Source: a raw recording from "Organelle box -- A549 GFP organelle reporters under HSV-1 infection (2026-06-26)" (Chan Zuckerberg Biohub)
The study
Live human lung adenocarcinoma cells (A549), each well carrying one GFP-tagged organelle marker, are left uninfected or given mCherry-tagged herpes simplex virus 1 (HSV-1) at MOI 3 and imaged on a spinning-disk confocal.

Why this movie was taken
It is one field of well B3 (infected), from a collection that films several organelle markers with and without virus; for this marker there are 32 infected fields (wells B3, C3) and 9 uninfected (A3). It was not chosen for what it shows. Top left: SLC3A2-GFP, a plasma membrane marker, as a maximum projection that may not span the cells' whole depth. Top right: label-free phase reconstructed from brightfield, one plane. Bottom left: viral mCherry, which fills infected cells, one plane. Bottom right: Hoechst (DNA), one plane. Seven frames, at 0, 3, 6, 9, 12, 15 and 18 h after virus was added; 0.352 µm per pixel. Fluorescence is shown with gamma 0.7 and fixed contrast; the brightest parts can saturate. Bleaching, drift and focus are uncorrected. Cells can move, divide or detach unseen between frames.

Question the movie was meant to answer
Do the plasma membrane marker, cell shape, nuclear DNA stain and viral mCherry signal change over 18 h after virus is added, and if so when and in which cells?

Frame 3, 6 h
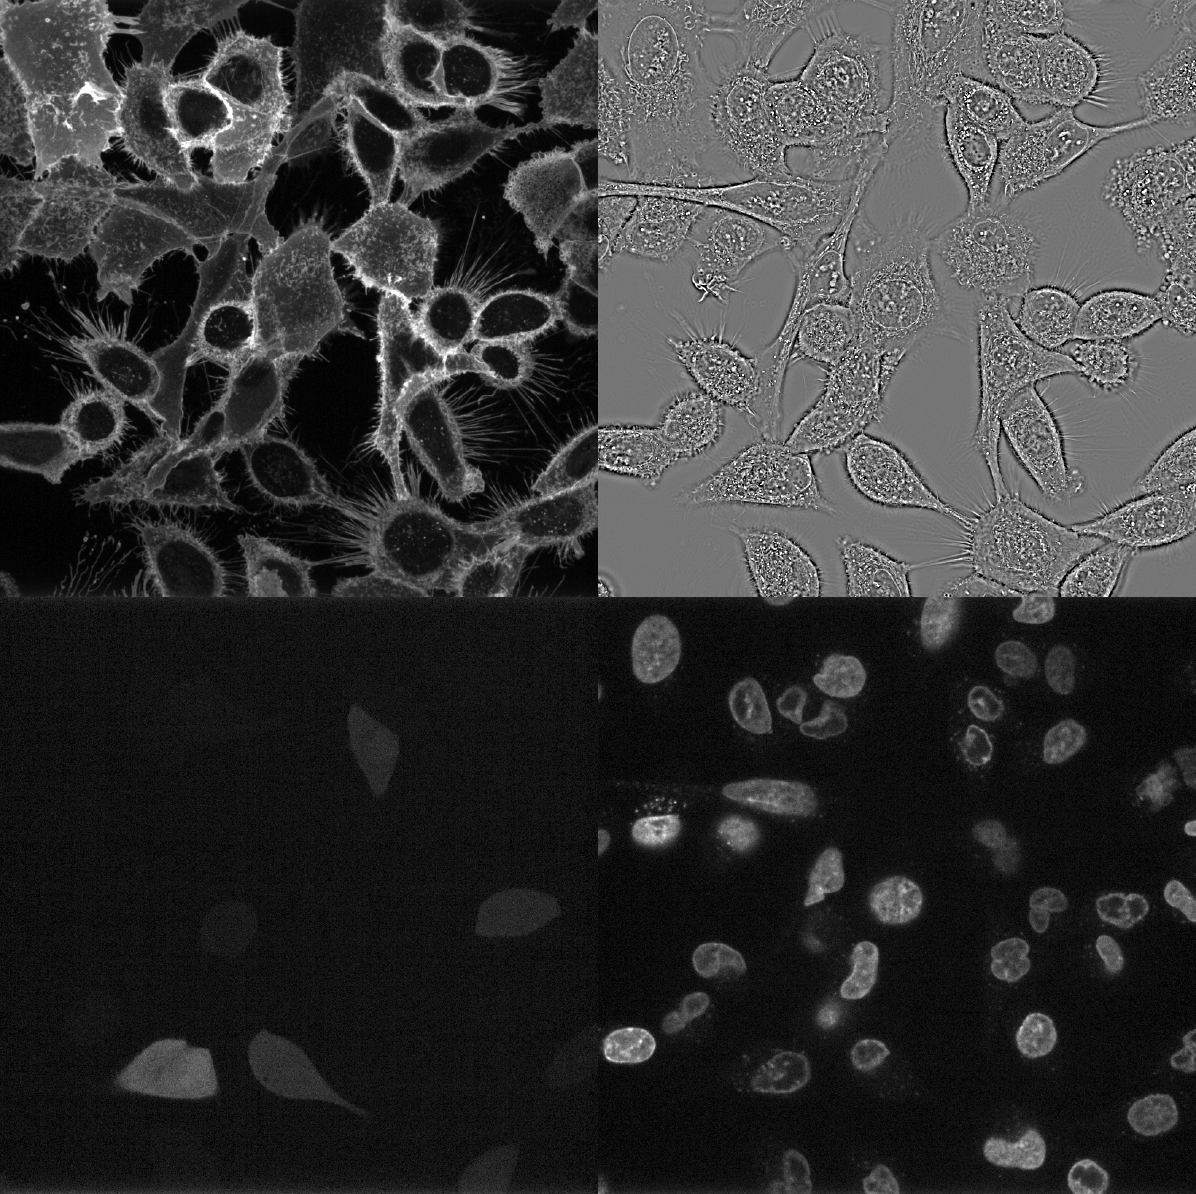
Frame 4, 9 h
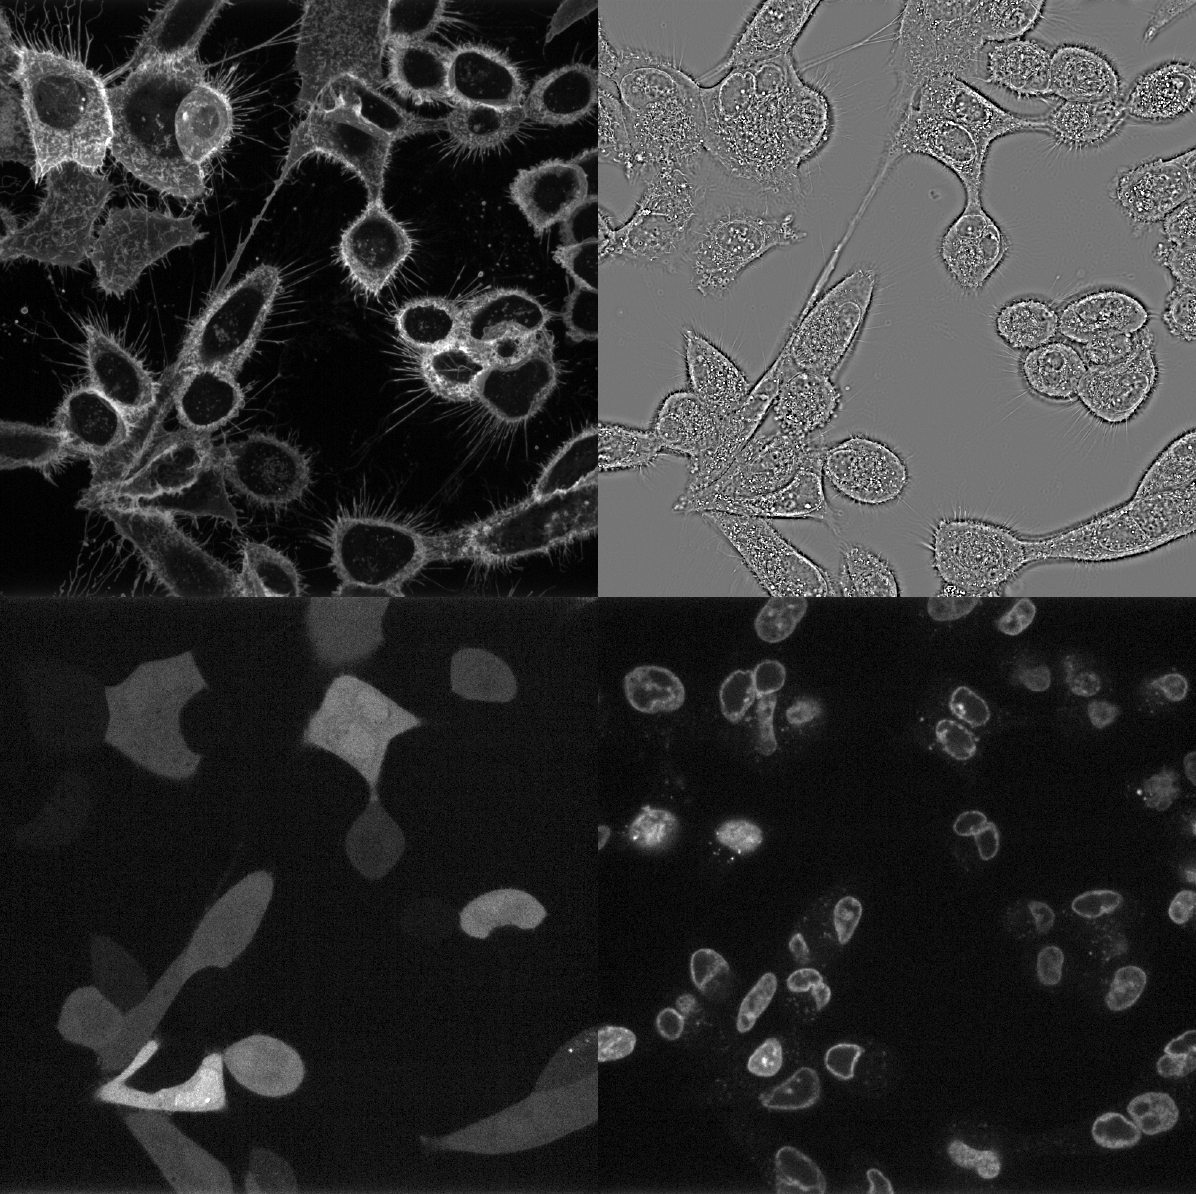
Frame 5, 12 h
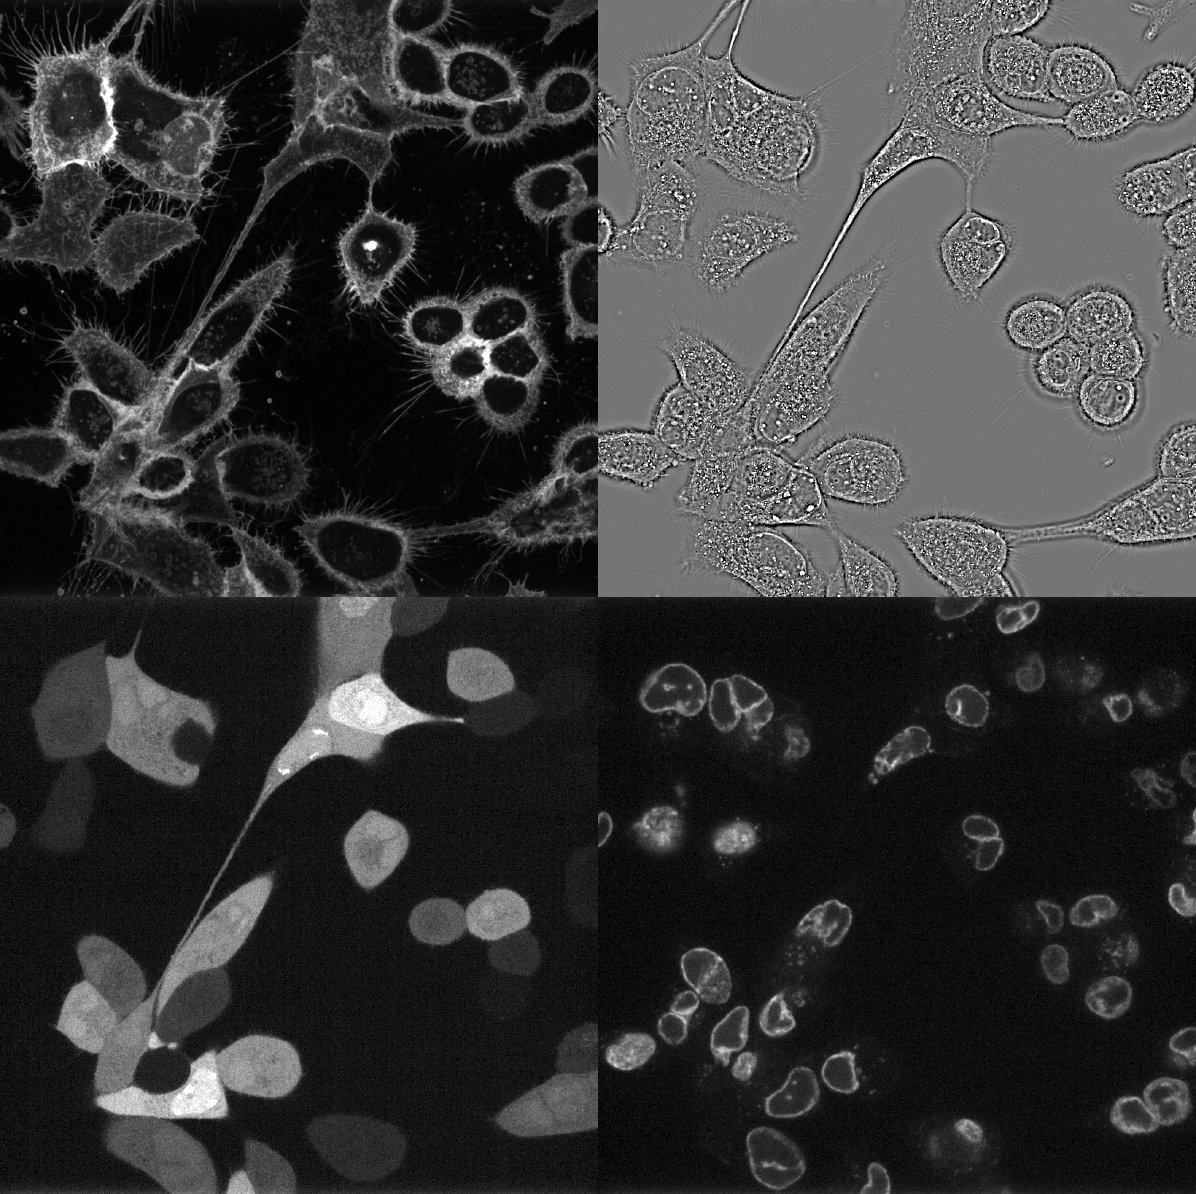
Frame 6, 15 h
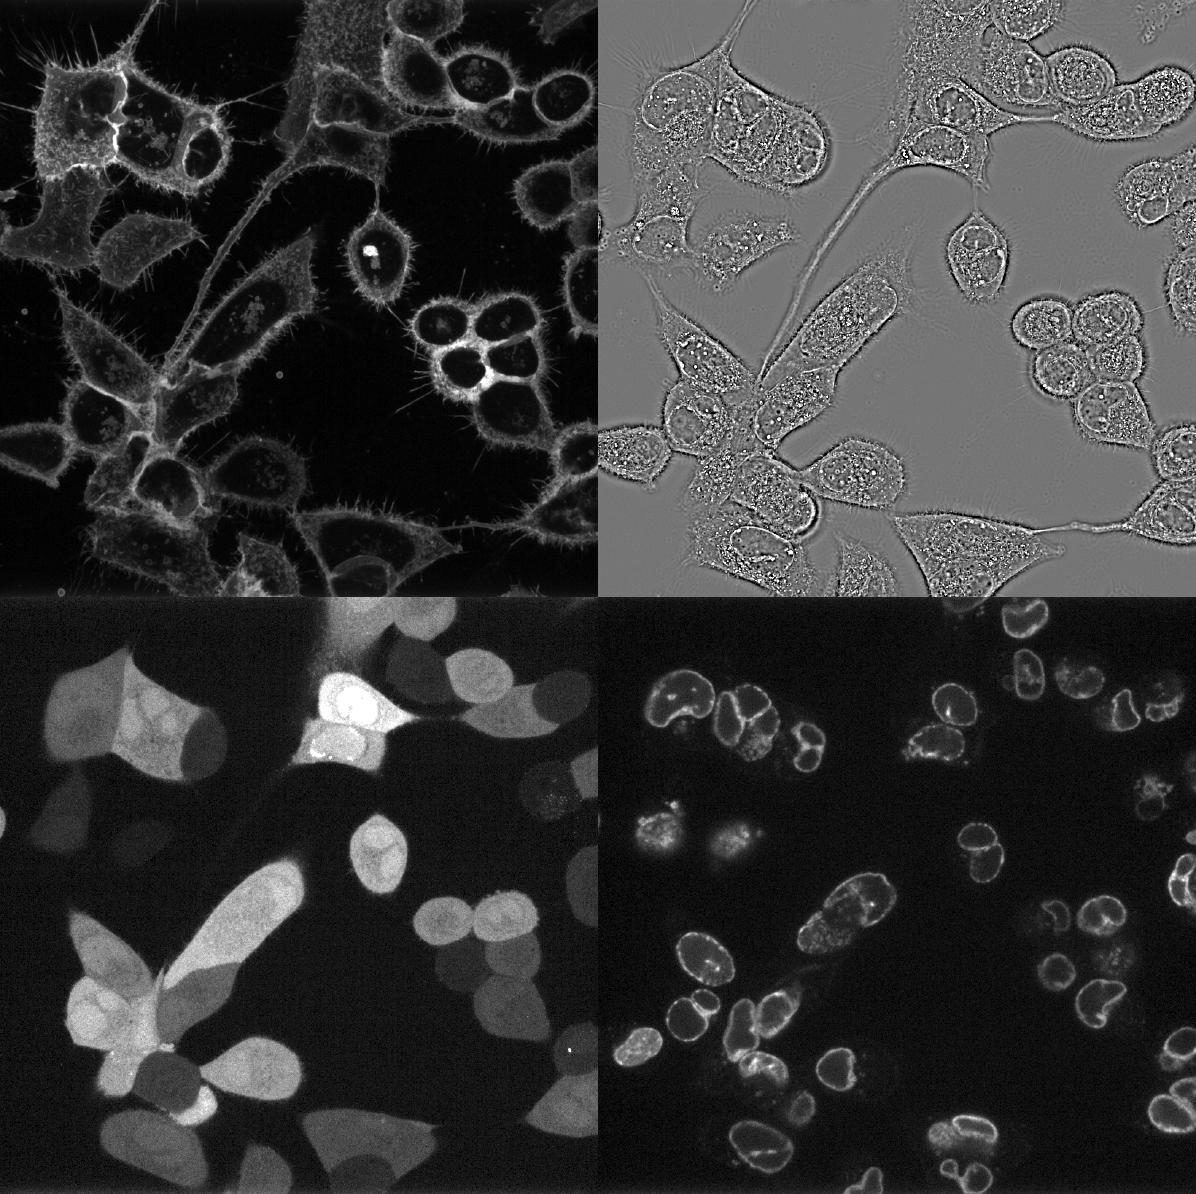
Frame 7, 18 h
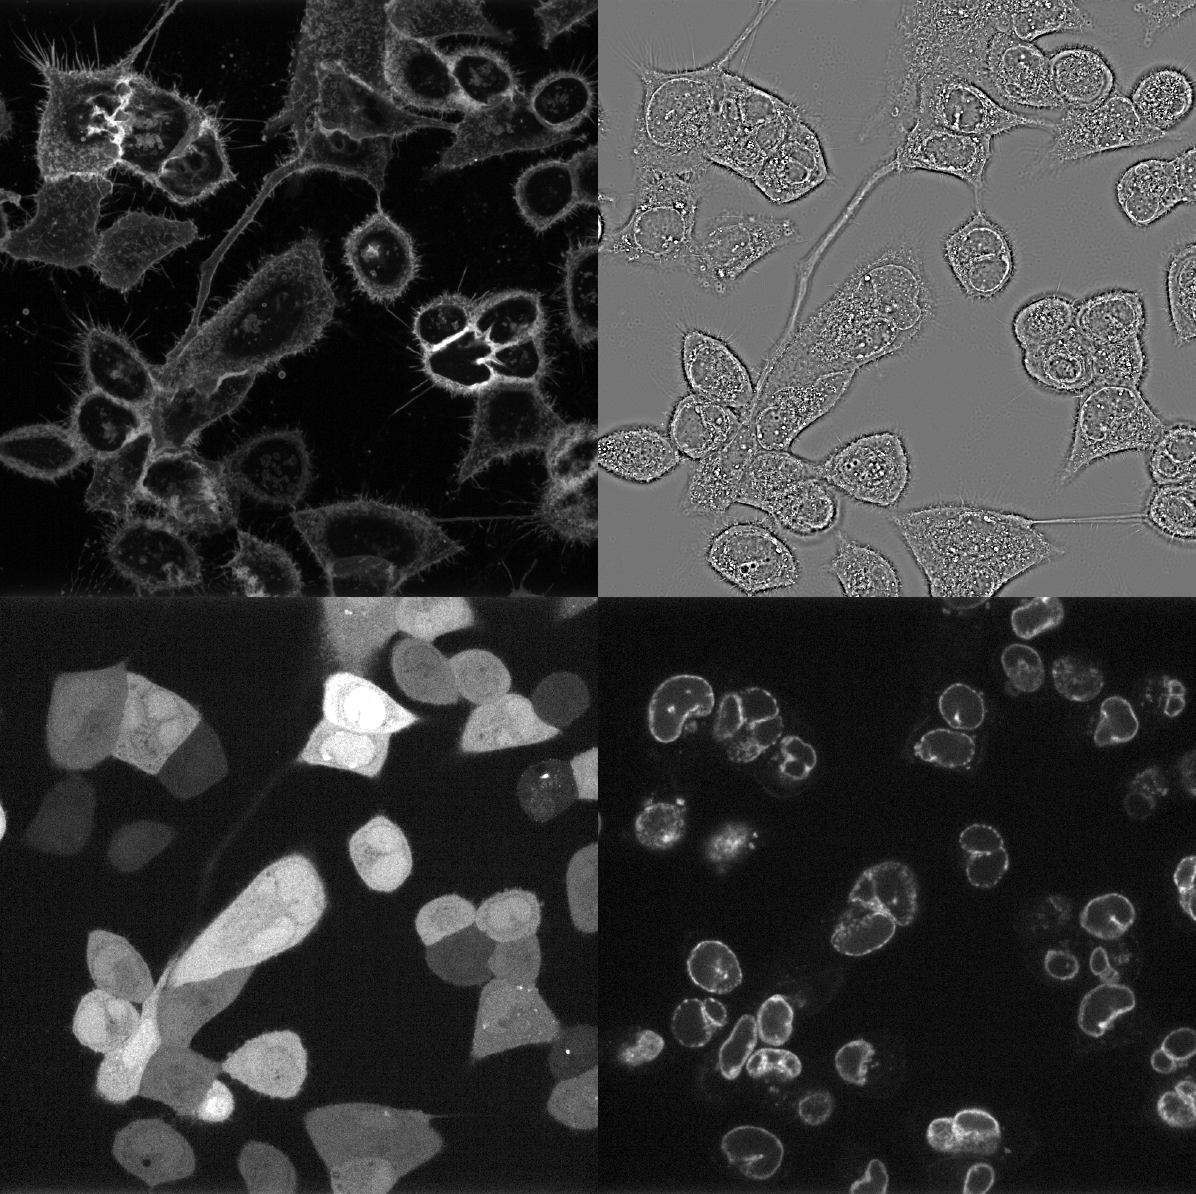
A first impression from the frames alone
Infected cells curve around rounded neighbours without mCherry, which then turn positive. At 9 h the multinucleate outline has a deep concave notch, and at 12 h it almost encircles a round dark cell. A second dark round cell is ringed by bright cells in the lower-left cluster at 12 h, and a positive bean-shaped cell curves around a dim neighbour at 9 h. Both dark cells are at least faintly positive by 15 h. The upper-left inset cell is larger and sits outside the notch at 15–18 h, so any engulfment was partial and reversible. Ordinary packing of a stiff round cell against a softer one, or overlap in one plane, could look the same. HSV-1 is known to spread across cell contacts, so a wrapped neighbour could receive virus this way, but delayed primary infection is equally possible.

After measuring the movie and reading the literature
Virus-positive cells mould around rounder, later-lighting neighbours
In herpes-infected lung cells, some virus-positive cells are deeply dented by a dimmer, rounder neighbour that usually lights up later, but being wrapped did not detectably speed lighting up compared with merely touching.

What could not be tested comes first: no z-stack of the virus signal, no blocked-spread control and no frames between the 3 h steps. Enclosure in 3D, the cause of the dents and the route of infection therefore stay open.

What is seen is clear. As infection proceeds, flat A549 cells retract and round up at different times and crowd together. In 3 of 3 named places a virus-positive cell is bent around a dimmer one with its own membrane rim and nucleus. Two contacts close to 260° and 325° at 12 h and open again; the second ring is made by more than one bright cell. Similar contacts occur in 3 of 3 other infected fields opened. Frequency in uninfected cells was not measured.

Two details change. Both round cells called dark at 12 h are already slightly positive (+13.4 and +14.7, against a 99th percentile of 12.8); empty spots ringed by bright cells in that frame reach only +5.5. The upper-left inset cannot be traced securely from 6 to 9 h.

Which cell is dented? In 65 unique high-contrast pairs from four infected fields the bright cell was concave in 24 and the dim in 24; the larger cell was concave in 30 and the smaller in 18 (p=0.11). Removing one blurred cell after the fact strengthens size (30 v 13, p=0.014), but also reveals that deep dents favour the bright cell (10 v 2, p=0.039). Brightness and size are confounded, so a softening of later-stage cells is not excluded.

Does wrapping pass on virus? With frame-specific thresholds, 5 of 9 wrapped, 4 of 11 touching and 1 of 8 isolated cells were positive by 12 h. Wrapped and touching do not differ at any of five thresholds (p=0.21-0.51); wrapped against isolated gives p=0.046-0.16, uncorrected, hand-classified and unblinded. One cell touching concave bright cells from 9 h stayed negative to 18 h. Contact also goes with rounding, and 49 of 62 hollow-looking nuclei at 6 h had no visible mCherry, against a control hollow fraction of 6 of 43. Such cells may be infected already; this is inference, not tracking.

Published mCherry HSV-1 imaging already shows staggered onset, and rounding is a known stage of infection. I judge packing plus staggered primary infection about 75% likely. What is left as new is a description of transient dents; the record reports none.

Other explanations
1. Virus passes across wrapped contacts (about 12% as a contributor). For: with frame-specific thresholds, positive by 12 h were 5 of 9 wrapped, 4 of 11 touching, 1 of 8 isolated; by 15 h 8 of 9, 9 of 11, 5 of 8. Wrapped v isolated p=0.046-0.16 across five thresholds, uncorrected. Against: wrapped v touching p=0.21-0.51; 2 of the 11 'wrapped' cells were already above threshold at 9 h; one cell touching concave bright cells from 9 h stayed at or below +5.9 to 18 h. Classes were set by hand, unblinded. Needed and not possible here: blocked-spread control, denser frames.
2. Later-stage infected cells are softer, so they get dented (about 20%, may add to packing). For: the deep-dent bias, 10 v 2. Against: absent at any depth; size confounds. Stiffness not measurable.
3. Entosis-like partial engulfment that fails (about 5%). For: 260-325° enclosure that reverses. Against: no closed vacuole seen; one ring is made by several cells. Needs z-stacks.
4. Overlap in z as the whole cause (under 10%). Against: near-background notch floors holding a nucleus, matching rims.
5. Mitotic rounding of the insets (under 5%): no condensed chromosomes seen there, unlike rounded control cells.

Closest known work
PMC5671993 (nearest; opened, passages): mCherry HSV-1 at MOI 5, onset varies over more than 3 h. Same: staggered reporter onset. Differs: Vero cells, most onsets 100-300 min, nothing on contact shape in the passages read.
PMC7948757 (opened, passages): asynchronous infection; rounding starts at the stage when gC-mCherry appears. Same: rounding and asynchrony. Differs: organelles, no neighbour indentation in the passages read; its rounding is not placed before its late reporter.
PMC10374626 (opened, passages): HSV-1 infection heterogeneity and neighbour state. Differs: HeLa immunofluorescence, no wrapping in the passages read.
PMC12524069 (not opened, abstract): entosis, stiff inner cell drawn into a softer host. Same: geometry. Differs: no virus, full internalisation.
Left as new: a description of transient dents between unequally bright infected A549 cells. Not finding it in ten searches is weak evidence of novelty.

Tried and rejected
Projection, averaging, excerpting: mCherry and Hoechst are single planes, so projection did not make the notches; GFP is a projection, so hollow GFP means rounded or tall, not measured shape. No frame averaging is described; 3 h spacing hides when contact began and weakens identity. Gamma exaggerates faint signal and compresses contrast. Selection: the named contacts were chosen by eye.
Withdrawn from my first version: 'dents go both ways equally'. That rested on 117 repeated interface-frames (46 v 39) including a blurred cell; excluding it gives 46 v 29 (p=0.064) and a deep-dent bias. Also narrowed: onset classes included two wrapped cells already positive at 9 h. A disc on the sandwiched other2 cell read 14.4 at one position and 7.1 at another at 15 h, so it was left out of the onset test. Dim cells below the segmentation cutoff are missing from the interface test. Early DNA margination in the upper-left inset was dropped as evidence because its identity is uncertain.

